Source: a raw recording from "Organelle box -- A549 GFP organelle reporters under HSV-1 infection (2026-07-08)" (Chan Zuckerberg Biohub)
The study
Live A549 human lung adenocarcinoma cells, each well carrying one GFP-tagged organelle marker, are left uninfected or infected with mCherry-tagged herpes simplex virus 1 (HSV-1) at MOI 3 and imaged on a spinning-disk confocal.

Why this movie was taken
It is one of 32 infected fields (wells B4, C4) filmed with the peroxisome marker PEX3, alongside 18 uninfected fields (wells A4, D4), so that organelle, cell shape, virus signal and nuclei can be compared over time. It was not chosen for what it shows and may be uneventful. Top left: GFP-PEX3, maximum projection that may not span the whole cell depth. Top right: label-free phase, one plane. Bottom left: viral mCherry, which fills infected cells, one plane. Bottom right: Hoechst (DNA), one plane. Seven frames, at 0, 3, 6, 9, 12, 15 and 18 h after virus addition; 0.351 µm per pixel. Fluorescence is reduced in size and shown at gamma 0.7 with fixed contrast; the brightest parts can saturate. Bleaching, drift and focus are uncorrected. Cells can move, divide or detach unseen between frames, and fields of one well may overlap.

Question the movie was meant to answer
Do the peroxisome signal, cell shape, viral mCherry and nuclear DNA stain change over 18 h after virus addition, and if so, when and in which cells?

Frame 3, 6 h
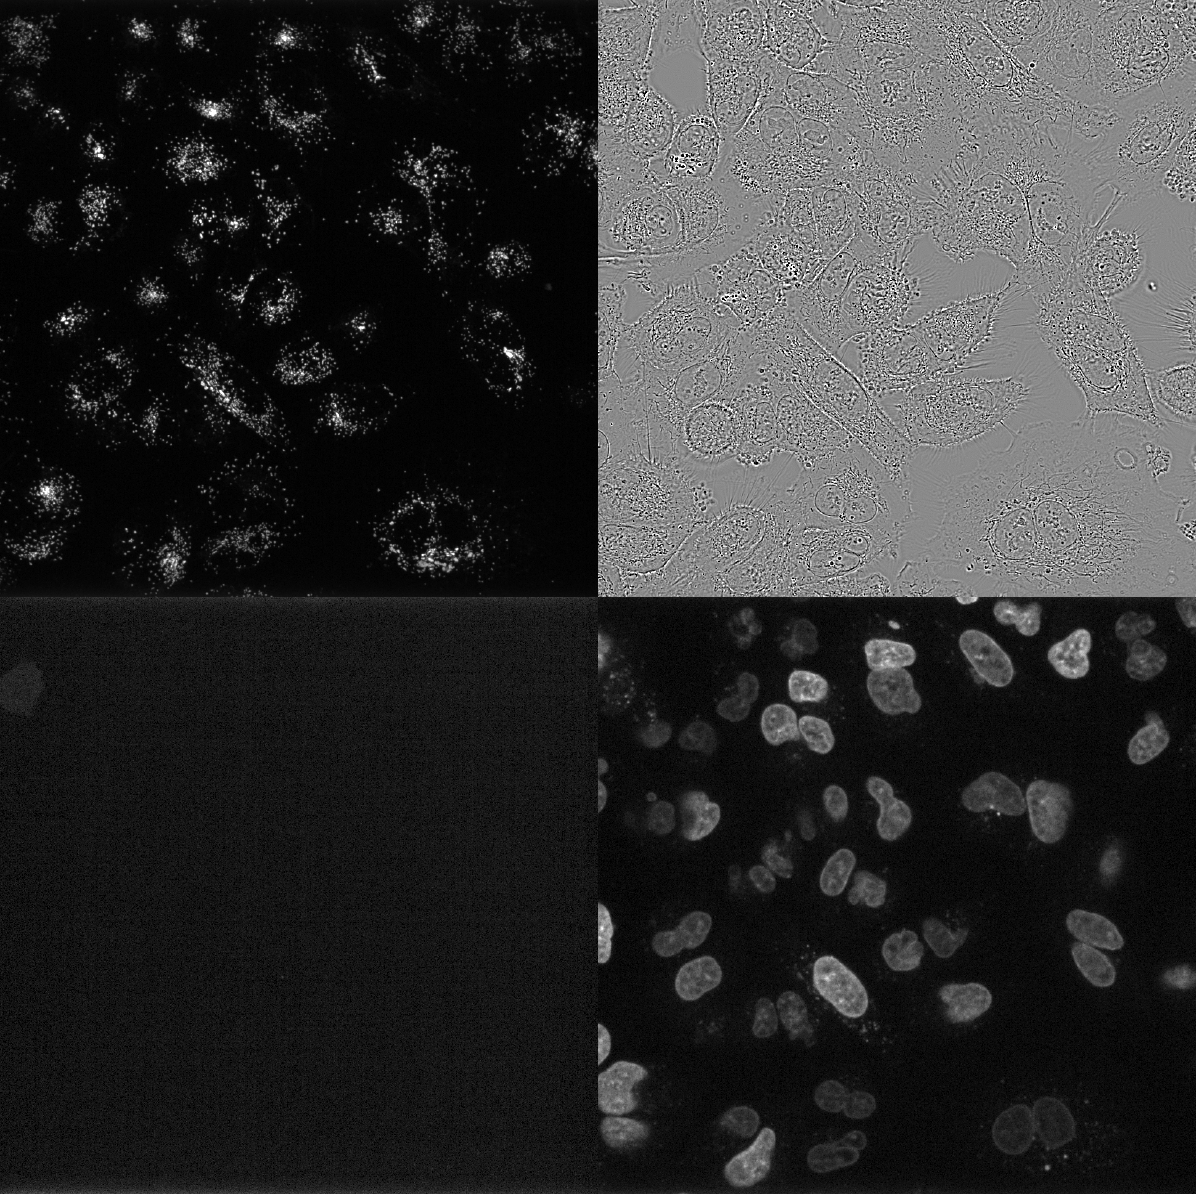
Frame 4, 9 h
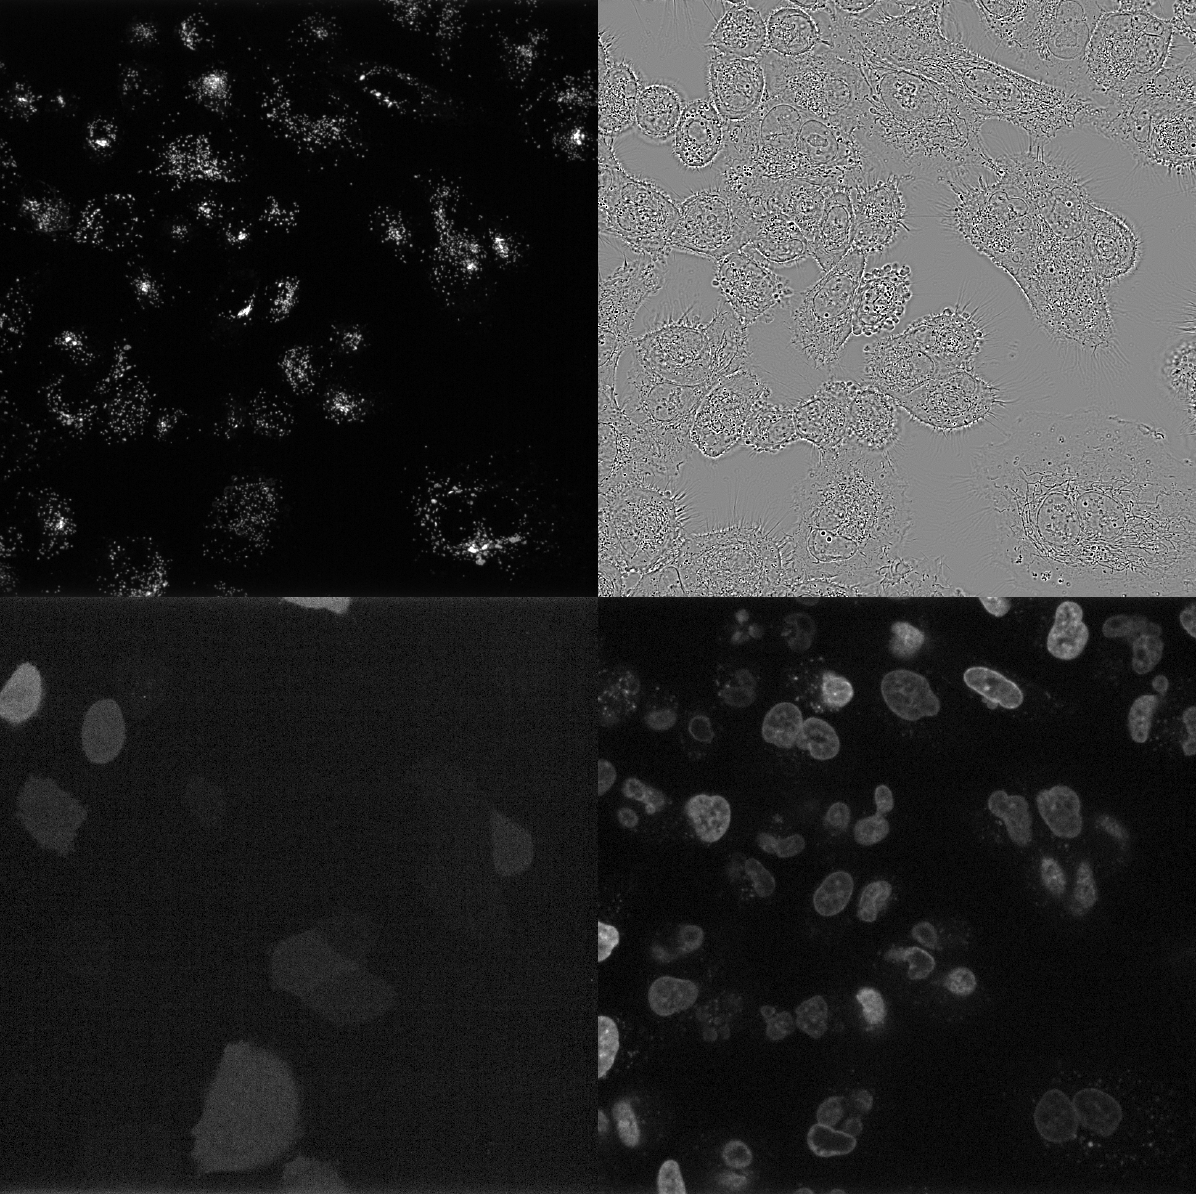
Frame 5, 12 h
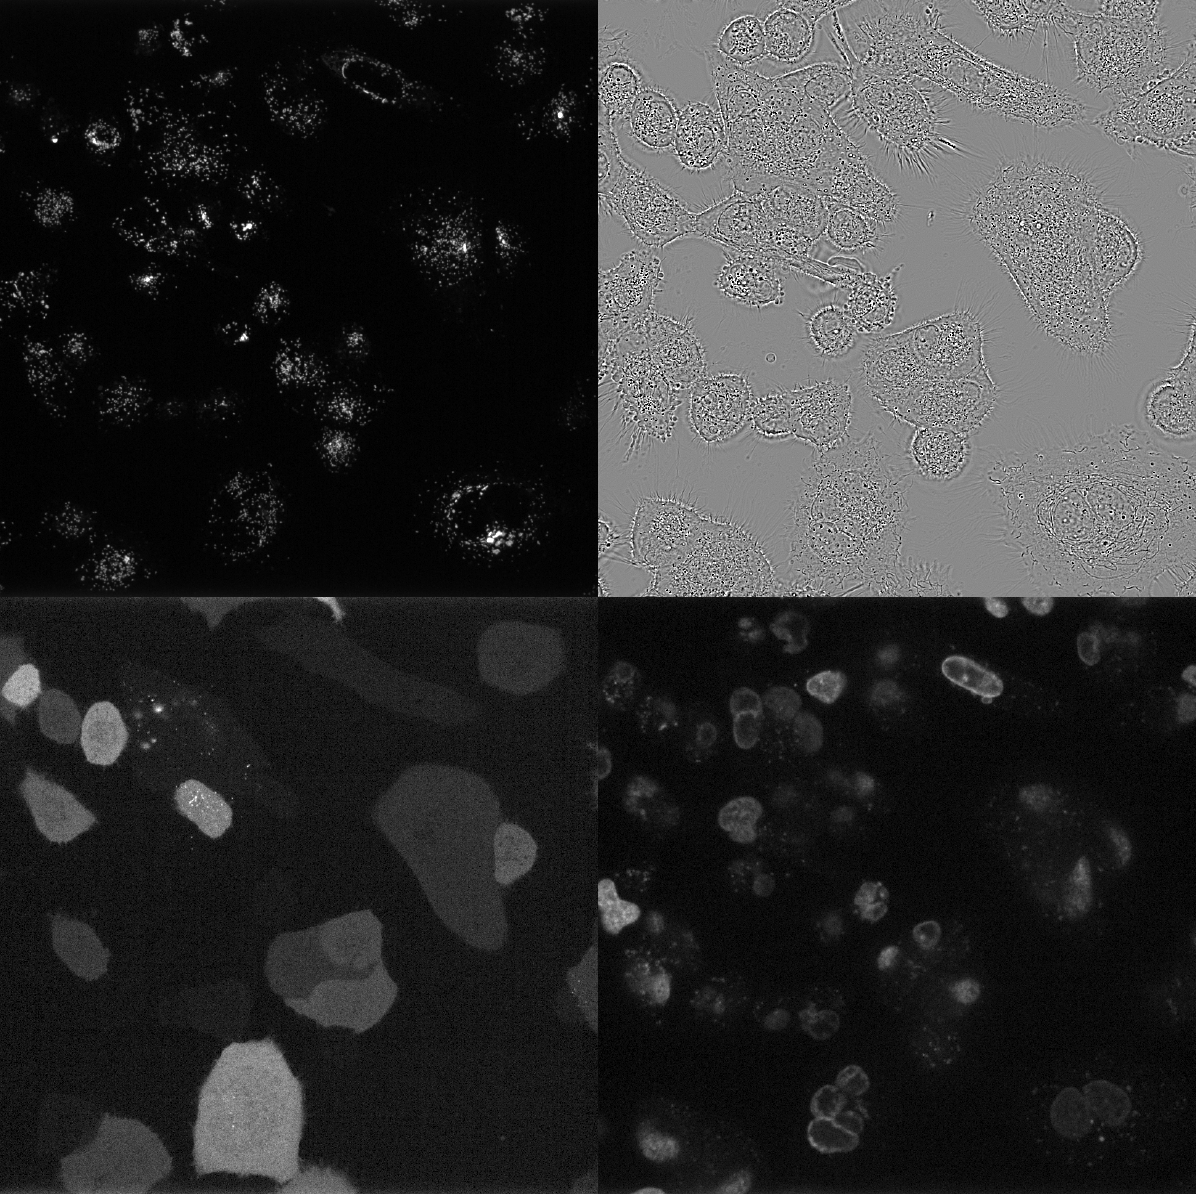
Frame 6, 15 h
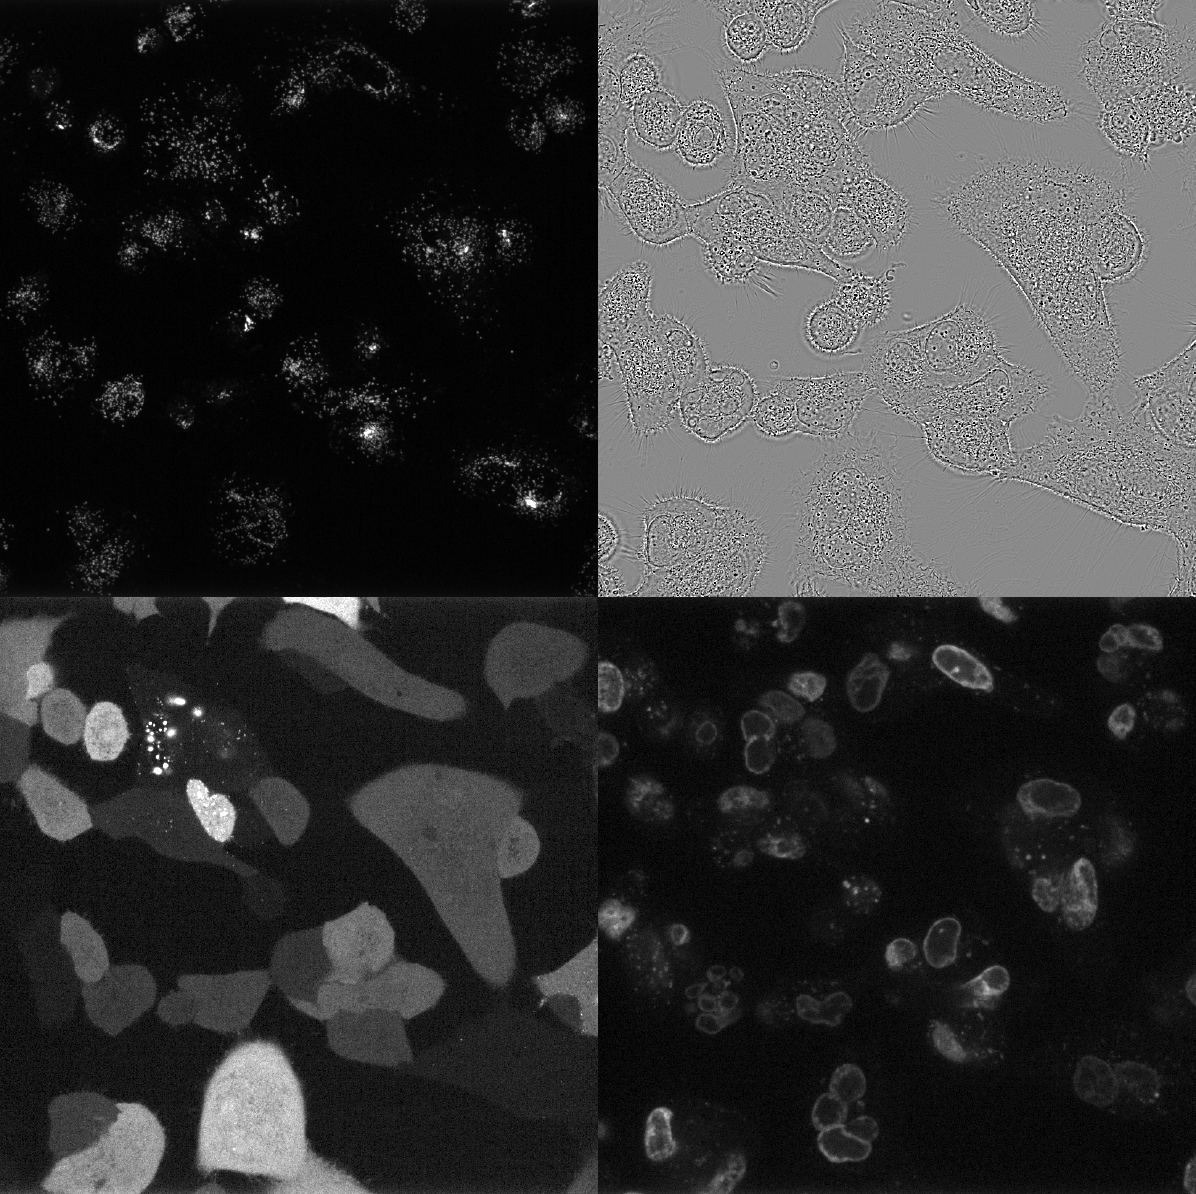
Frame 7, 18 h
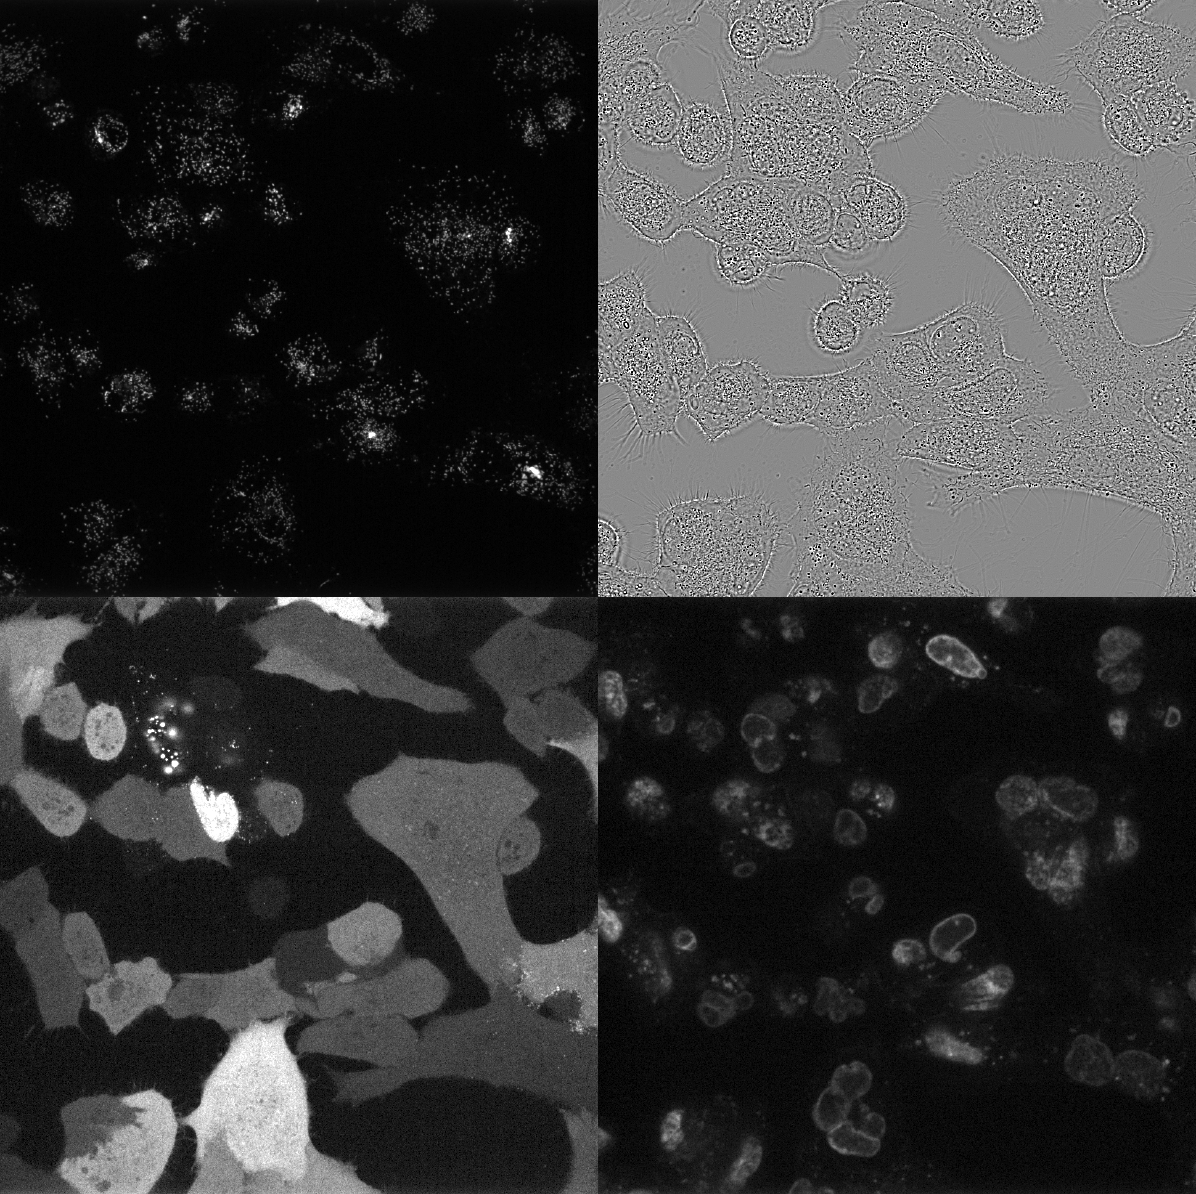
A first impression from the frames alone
GFP-PEX3 falls before most cells show viral reporter, then levels off. Seen: total GFP-PEX3 is about 70% of its starting level at 6 h, when only one cell is mCherry-positive. It is just over half at 9 h and about 40% from 12 to 18 h, while mCherry keeps rising. Puncta stay discrete but dim. The loss therefore leads detectable reporter, and it stops just as viral product accumulates fastest. Known: HSV-1 is reported to increase peroxisome biogenesis, which makes a fall unexpected, and early host shutoff removes host mRNA. Inference: the tagged protein loses new synthesis and decays until a stable or protected pool remains. Peroxisome turnover, or selective loss of PEX3 from persisting peroxisomes, are alternatives. The uninfected fields examined do not lose signal, so bleaching is unlikely to be the main cause.

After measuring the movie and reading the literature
Peroxisome marker fades before viral glow appears
In three filmed fields of herpes-infected lung cells the total glow of a tagged peroxisome protein fell by more than half over 18 hours, and in both infected cells that could be followed the fall began before the virus's red signal was clear; the cause was not tested, and cells rounding up, leaving the view and bleaching all contribute or could.

What could not be tested comes first. These movies hold only a GFP maximum projection, with no mock-inoculated, density-matched wells, no synthesis block and no second peroxisome marker. The cause of the fall is therefore inferred.

A549 cells carrying GFP-PEX3 keep discrete peroxisomes during HSV-1 infection, but the field's signal falls: 0.69 of its start at 6 h, 0.51 at 9 h and 0.33-0.36 from 12 to 18 h. mCherry covers no more than background at 6 h and 60% of the field at 18 h. The reader's numbers hold. All 3 infected fields, from two wells, fall to 0.33-0.46 by 18 h; 0 of 3 uninfected fields fall. A clear drop by 6 h occurs in 2 of 3 infected fields, both in well C4.

Field total is not loss per cell. Cells retract and gaps open, cell-covered area falls from 94 to 71% and GFP footprint nearly halves. Controls began sparser and filled in. Their dots dim too, to 0.70-0.77 against 0.59-0.60 in infected fields, so stable control totals do not dismiss bleaching.

Tracking separates part of this. In 2 of 2 infected cells followed throughout, signal fell before clear mCherry: a flat giant to 0.57 at 12 h, and a cell in well B4 to 0.64 at 9 h. In 3 of 3 tracked uninfected cells, all in well A4, it stayed level or rose. These are few, hand-boxed and chosen for ease. Individual dots in one uninfected cell dimmed by half, as much as in the infected cells, while its dots multiplied; the B4 infected cell also gained dots.

The projection could produce part of the result. It undercounts overlapping dots in rounded or clumped cells, and sums rise again as cells spread (262 to 327; 395 to 518). The giant did not round, but its peroxisomes clumped.

The plateau fails: 0 of 2 other infected fields show it, and dots keep dimming in the main field. A protected pool is not needed.

The best account is ordinary: infection stops replacement and growth, leaving turnover and bleaching unopposed, with cell loss and shape change on top. Reporter-positive and negative dots do not differ consistently, which fits an early effect in exposed cells or a well-wide one.

No paper accompanies the data. The nearest, PMC5676043, tracked 400 tagged host proteins under HSV-1 and found 4 responding; bulk proteomics shows wide late decline (PMC7539533). What is left as new is only this marker in these cells. Catalase-stained peroxisomes kept their size (PMC7948757), and increased numbers are cited (PMC9366835).

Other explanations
1. Photobleaching alone (about 12%). Against: 3 of 3 tracked uninfected cells do not lose total signal. For: puncta dim in 3 of 3 control fields, to 0.70-0.77 against 0.59-0.60 in infected fields, so bleaching offset by synthesis is possible. The reader's 'bleaching unlikely' is too strong.
2. Cell loss plus maximum-projection geometry (contributes; sole cause about 18%). For: area, footprint and cluster loss; overlapping peroxisomes in rounded or clumped cells are undercounted; 0.2-0.4% of giant-box pixels are near saturation. The B4 cell's sum rises 262 to 327 as it spreads, and an isolated pair rises 395 to 518 from 12 to 18 h. Against: the giant loses signal without rounding, but its peroxisomes clump.
3. Pexophagy or virus-directed PEX3 degradation (about 10%). For: per-cell loss, and the giant's puncta fall 170 to 127. Against: the B4 cell's puncta rise 99 to 184. No lysosomal or second peroxisome marker.
4. Density or well effect (contributor). Infected fields start denser (footprint 0.32-0.38 v 0.19-0.28), so control totals rise partly by growth into gaps. Inoculum or medium effects are not controlled. Reporter-positive and negative puncta do not differ consistently: 9 h main 0.066 v 0.078 (positive dimmer, p 0.003), C4_7 0.086 v 0.081 and B4_15 0.089 v 0.079 (not different); 18 h main positive dimmer, C4_7 positive brighter. A well-wide effect therefore stays open.
5. Stable protected pool behind a plateau: not supported. Plateau in 0 of 2 other fields; slowing after 12-15 h in the two tracked cells is confounded by spreading.

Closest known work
Nearest: PMC5676043 (opened in passages; Dynamic Proteomics of HSV infection). Same: live imaging of fluorescent-tagged host proteins in single HSV-1-infected cells; SUMO2 falls from about 2 h, and RPAP3 also falls. Differs: only 4 of 400 proteins significantly responded, imaged for about 12 h; my search of the text for PEX and peroxisom returned no PEX3 passage. Left as new: only the case of GFP-PEX3 in A549 cells.
PMC7539533 (opened in passages; temporal HSV-1 proteomics to 18 h). Same: 496 human proteins fall more than 2-fold, mostly late, with a general shift fitting host shutoff. Differs: bulk; no PEX or peroxisom passage in the text; supplementary tables, which may list PEX3, not seen.
PMC7948757 (opened in passages). Catalase-stained peroxisomes show no significant change in size and no obvious change of location. Differs: fixed fibroblasts, matrix marker, size not intensity.
PMC9366835 (opened in passages). States that HSV-1 increases peroxisome biogenesis and numbers, citing the group's earlier work, which I did not find in the search. Number is not tagged-PEX3 intensity, so no direct contradiction.
PMC5320731 (opened in passages). VP16 dampens peroxisomal MAVS signalling; no PEX3 passage found.
PMC7925104 (abstract only). Host shutoff at RNA level over the first 8 h.
PMC7064786 (abstract only). HIV-1 Vpu depletes peroxisomes; different virus and mechanism.

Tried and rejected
Nuclear counting for per-cell normalisation: lobed nuclei and fading single-plane Hoechst made counts unstable (74, 70, 63, 73, 56, 70, 70).
GFP cluster count: rough proxy only; per-cluster totals overlap between infected (0.46-0.62) and uninfected (0.60-0.87) at their edges, and division biases them.
mCherry-positive versus negative puncta: no consistent difference from 9 h; puncta are not independent and the few 'positives' at 0-6 h are threshold noise.
Pair box at 0-9 h: other cells may occupy it; used only from 12 h.
Third infected track (B4_15 right edge): dropped because it leaves the frame and the boxes miss it early (93, 145, 315, 241, 199, 128); it neither supports nor opposes.
The controls' tracked cells: the two that rise to 1.38 and 1.58 use boxes that grow or sit near the edge and may admit neighbours.

